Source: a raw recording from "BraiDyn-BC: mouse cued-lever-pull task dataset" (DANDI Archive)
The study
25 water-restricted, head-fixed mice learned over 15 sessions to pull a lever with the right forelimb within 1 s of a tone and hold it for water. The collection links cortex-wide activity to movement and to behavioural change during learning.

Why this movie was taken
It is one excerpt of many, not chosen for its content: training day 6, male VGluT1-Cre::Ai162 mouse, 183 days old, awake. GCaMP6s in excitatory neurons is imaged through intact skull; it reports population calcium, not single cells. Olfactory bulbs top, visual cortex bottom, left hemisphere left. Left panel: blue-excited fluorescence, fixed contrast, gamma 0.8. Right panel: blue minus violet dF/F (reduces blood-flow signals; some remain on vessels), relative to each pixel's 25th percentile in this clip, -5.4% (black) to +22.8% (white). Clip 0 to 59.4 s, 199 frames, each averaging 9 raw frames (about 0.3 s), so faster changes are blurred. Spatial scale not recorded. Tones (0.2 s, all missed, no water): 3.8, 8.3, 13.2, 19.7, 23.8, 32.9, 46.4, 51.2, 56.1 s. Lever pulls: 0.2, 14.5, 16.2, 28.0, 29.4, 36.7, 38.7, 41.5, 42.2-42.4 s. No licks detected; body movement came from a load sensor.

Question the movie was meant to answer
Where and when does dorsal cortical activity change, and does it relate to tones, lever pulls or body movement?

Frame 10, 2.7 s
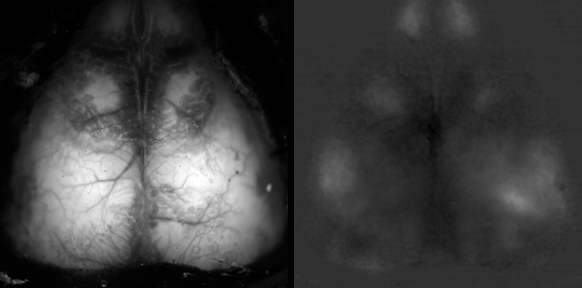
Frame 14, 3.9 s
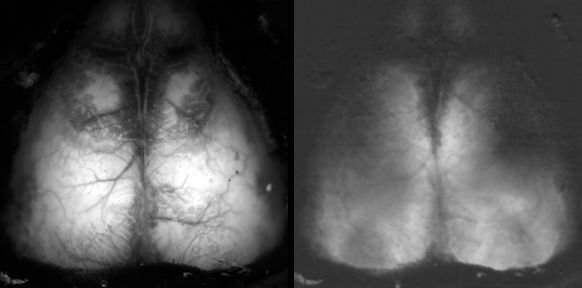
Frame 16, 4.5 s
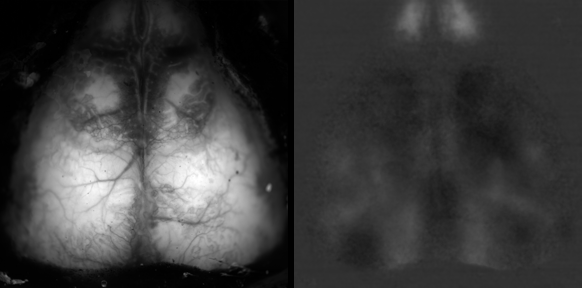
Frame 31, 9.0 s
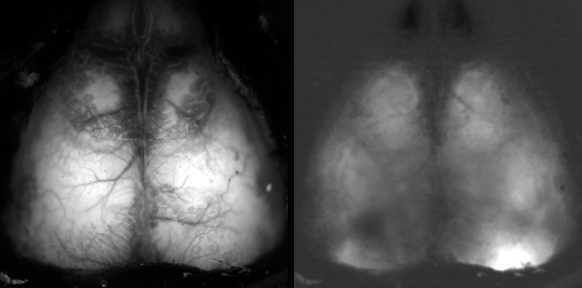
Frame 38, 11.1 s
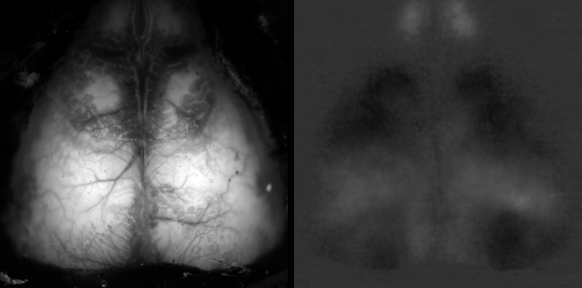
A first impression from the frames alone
Three midline surges follow the same precursor: bulbs on, then a right lateral-posterior focus. The notes describe these steps separately, but they line up as a recurring order. The bulbs and right lateral-posterior focus are on at 2.4-2.7 s, the midline rises from 3.0 s and surges at 3.9 s. The bulbs peak at 54.0-54.3 s, the right focus appears at 54.9 s with faint medial frontal signal, and the surge comes at 55.2 s. The bulbs and focus are on at 56.7-57.6 s, and the midline surges at 58.2 s. After the first two surges the bulbs rise again one frame later, and cortex then falls, leaving weak medial visual strips. Inference: a sniff-whisk or arousal bout could lead into midline recruitment, or one brainstem or neuromodulatory event could drive each step with its own delay. Counterexamples exist: bulbs with the band at 11.1 and 34.5 s lead to central activity or a trough instead. Three cases chosen by eye may be chance.

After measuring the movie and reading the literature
Bulb-then-patch lead-in to midline surges does not repeat
In this one-minute clip the four strongest surges of midline cortex were each preceded by brighter olfactory bulbs and a right-sided patch, but in five other clips this happened before only 7 of 29 strong surges, as often as expected by chance.

Tests still missing come first: the full session at the raw 30 Hz, and breathing, whisker and pupil data. They were not available, so no cause is tested.

The first reader proposed that midline cortex surges (medial frontal plus retrosplenial) at 3.9, 55.2 and 58.2 s are announced by olfactory bulbs and then a right lateral-posterior focus.

Seen: the surges are real. They reach 13, 21 and 9%, appear in the uncorrected blue panel, and occur without measurable image shift.

Also seen: within this clip the lead-in has some support. At a strict threshold there are four surges, the three named and one at 48.0 s. All four (4 of 4) have a bulb-plus-focus onset in the preceding 1.8 s, more than time-shifted data give (p 0.01-0.04). My thresholds were set after seeing these traces. With weaker surges included it is 4 of 6 (p 0.07-0.09), then 5-6 of 12 (not above chance). Eight of 12 bulb-plus-focus onsets lead to no surge. Bulb signal above 3% comes shortly before 69% of frames, and had fallen by the frame before two of the surges. The focus sits in different places each time.

The decisive test is repetition. In five other clips the lead-in comes before 7 of 29 strong surges, with 7.5 expected, and before 1 of 9 in the same mouse. One resting clip and one task clip lean positive, with p 0.03-0.10 among many tests. Bulb level before midline peaks is clearly below chance in three of the five. So the sequence is not a rule in these six clips from four mice. A session-specific effect stays possible, about 10%.

My draft favoured the reverse order. I withdraw it. The bulb change across a peak is positive in 44 of 52 peaks, but it mostly reflects a low before the peak: afterwards bulb level is clearly above chance in 1 of 6 clips, and bulb rises follow midline peaks above chance in 1 of 6.

Could data handling produce it? Averaging nine frames (0.3 s) hides faster order and blurs one-frame leads. A one-minute excerpt gives very few surges, so chance alignments are likely. Widefield projection mixes depth and neighbouring areas; dim pixels, such as the bulbs, are damped; slow blood-flow residue is not excluded. Per-pixel baseline only shifts offsets. My regions were placed by hand.

Nearest opened paper: the dataset paper, stating that bulb and retrosplenial traces match pupil dilation around pulls. PMC6510533 describes bilateral ongoing activity strongest near the midline. Nothing new is established beyond these.

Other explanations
1. Sniff-whisk or arousal bout that leads into midline surges, general rule: about 5%. For: 4 of 4 here, and weak leanings in two other clips. Against: 7 of 29 elsewhere at chance; pre-peak bulb level clearly low in three of five other clips (z -2.4 to -2.8).
2. Real but confined to this session or state: about 10%. For: 4 of 4. Against: same mouse 1 of 9 on two other days. Needs the full session.
3. Shared arousal/movement event with variable delays, making some orderings common: about 10%. For: authors' statement that bulb and retrosplenial traces match pupil dilation. Against/untested: no pupil data here.
4. Tone or pull response: surge 14 (3.9 s) begins at the 3.8 s tone; 161, 185 and 195 do not, and most tones give no surge. Not general.
5. Movement or correction artefact for the surges: not supported. Slow blood-flow residue in bulbs untested; violet frames unavailable.
6. Epileptiform GCaMP events: 0.3 s averaging prevents a width test. Authors report none; PMC5604087 found none in 0/7 Slc17a7-Cre;Ai95 but 1/5 in Slc17a7;Camk2a;Ai93, and did not list Ai162 in the passages read. Under 5%, untested.

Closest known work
Nearest opened: PMC12307678, same dataset: bulb and retrosplenial traces both match pupil dilation around pulls. Differs: pull-aligned, no order before spontaneous surges.
PMC6510533 (opened): ongoing bilateral widefield fluctuations stronger near the midline. Differs: no bulbs, no precursor.
PMC5604087 (opened): large brief GCaMP events; rival only.
Abstract only: PMC3610170 (awake bulb calcium predicted by sniff timing), PMC10238096 (neuromodulatory axons track pupil and whisking), PMC13326863 (whisking twitches followed by pupil dilation).
What is left as new: nothing established. The 4 of 4 ordering in one clip is not described in what I read, but did not repeat.

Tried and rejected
WITHDRAWN: my first draft claimed the reverse order (midline surge, then bulb rise). For: bulb change after minus before the peak is positive in 44 of 52 peaks (60/72 and 27/33 at other thresholds), above nearly all shifts in 5 of 6 clips. Against: that contrast mostly reflects a low before the peak. Bulb level 0.6-1.5 s after the peak exceeds shifts clearly in only 1 of 6 clips (rest clip, p<0.01), borderline in two (p 0.05, 0.06), not in three (p 0.22-0.63). Starting from bulb rises, a midline peak precedes them above chance in 1 of 6 clips (5 of 7, p 0.03), borderline in one (3 of 6, p 0.06). At 2 SD, p is 0.07 in main and 0.10 in rec_16130875; away from tones, pulls and licks rec_16130875 turns negative (-0.9, n=2); global and M2 peaks behave alike in most task clips, V1 mostly not. So a low bulb signal before task-clip peaks remains a post hoc lead only.
Also corrected: my draft said frame 161 lacked the precursor; that held only for stricter thresholds.
Also against my reading: midline-contrast peaks have a recent conjunction in 6 of 9 against base 54% in main, though 11 of 39 in the five others; focus right-minus-left before midline peaks in rec_16130875, z 1.79, p 0.04; rec_16131019 9 of 15 against 47%.
Cross-correlation: bulb leading midline is -0.25 to -0.02 at leads of 0.3-2.4 s in main. Surge maps: 14/185 r 0.76, 185/195 0.74, 161/195 0.76, but 14/195 0.34.

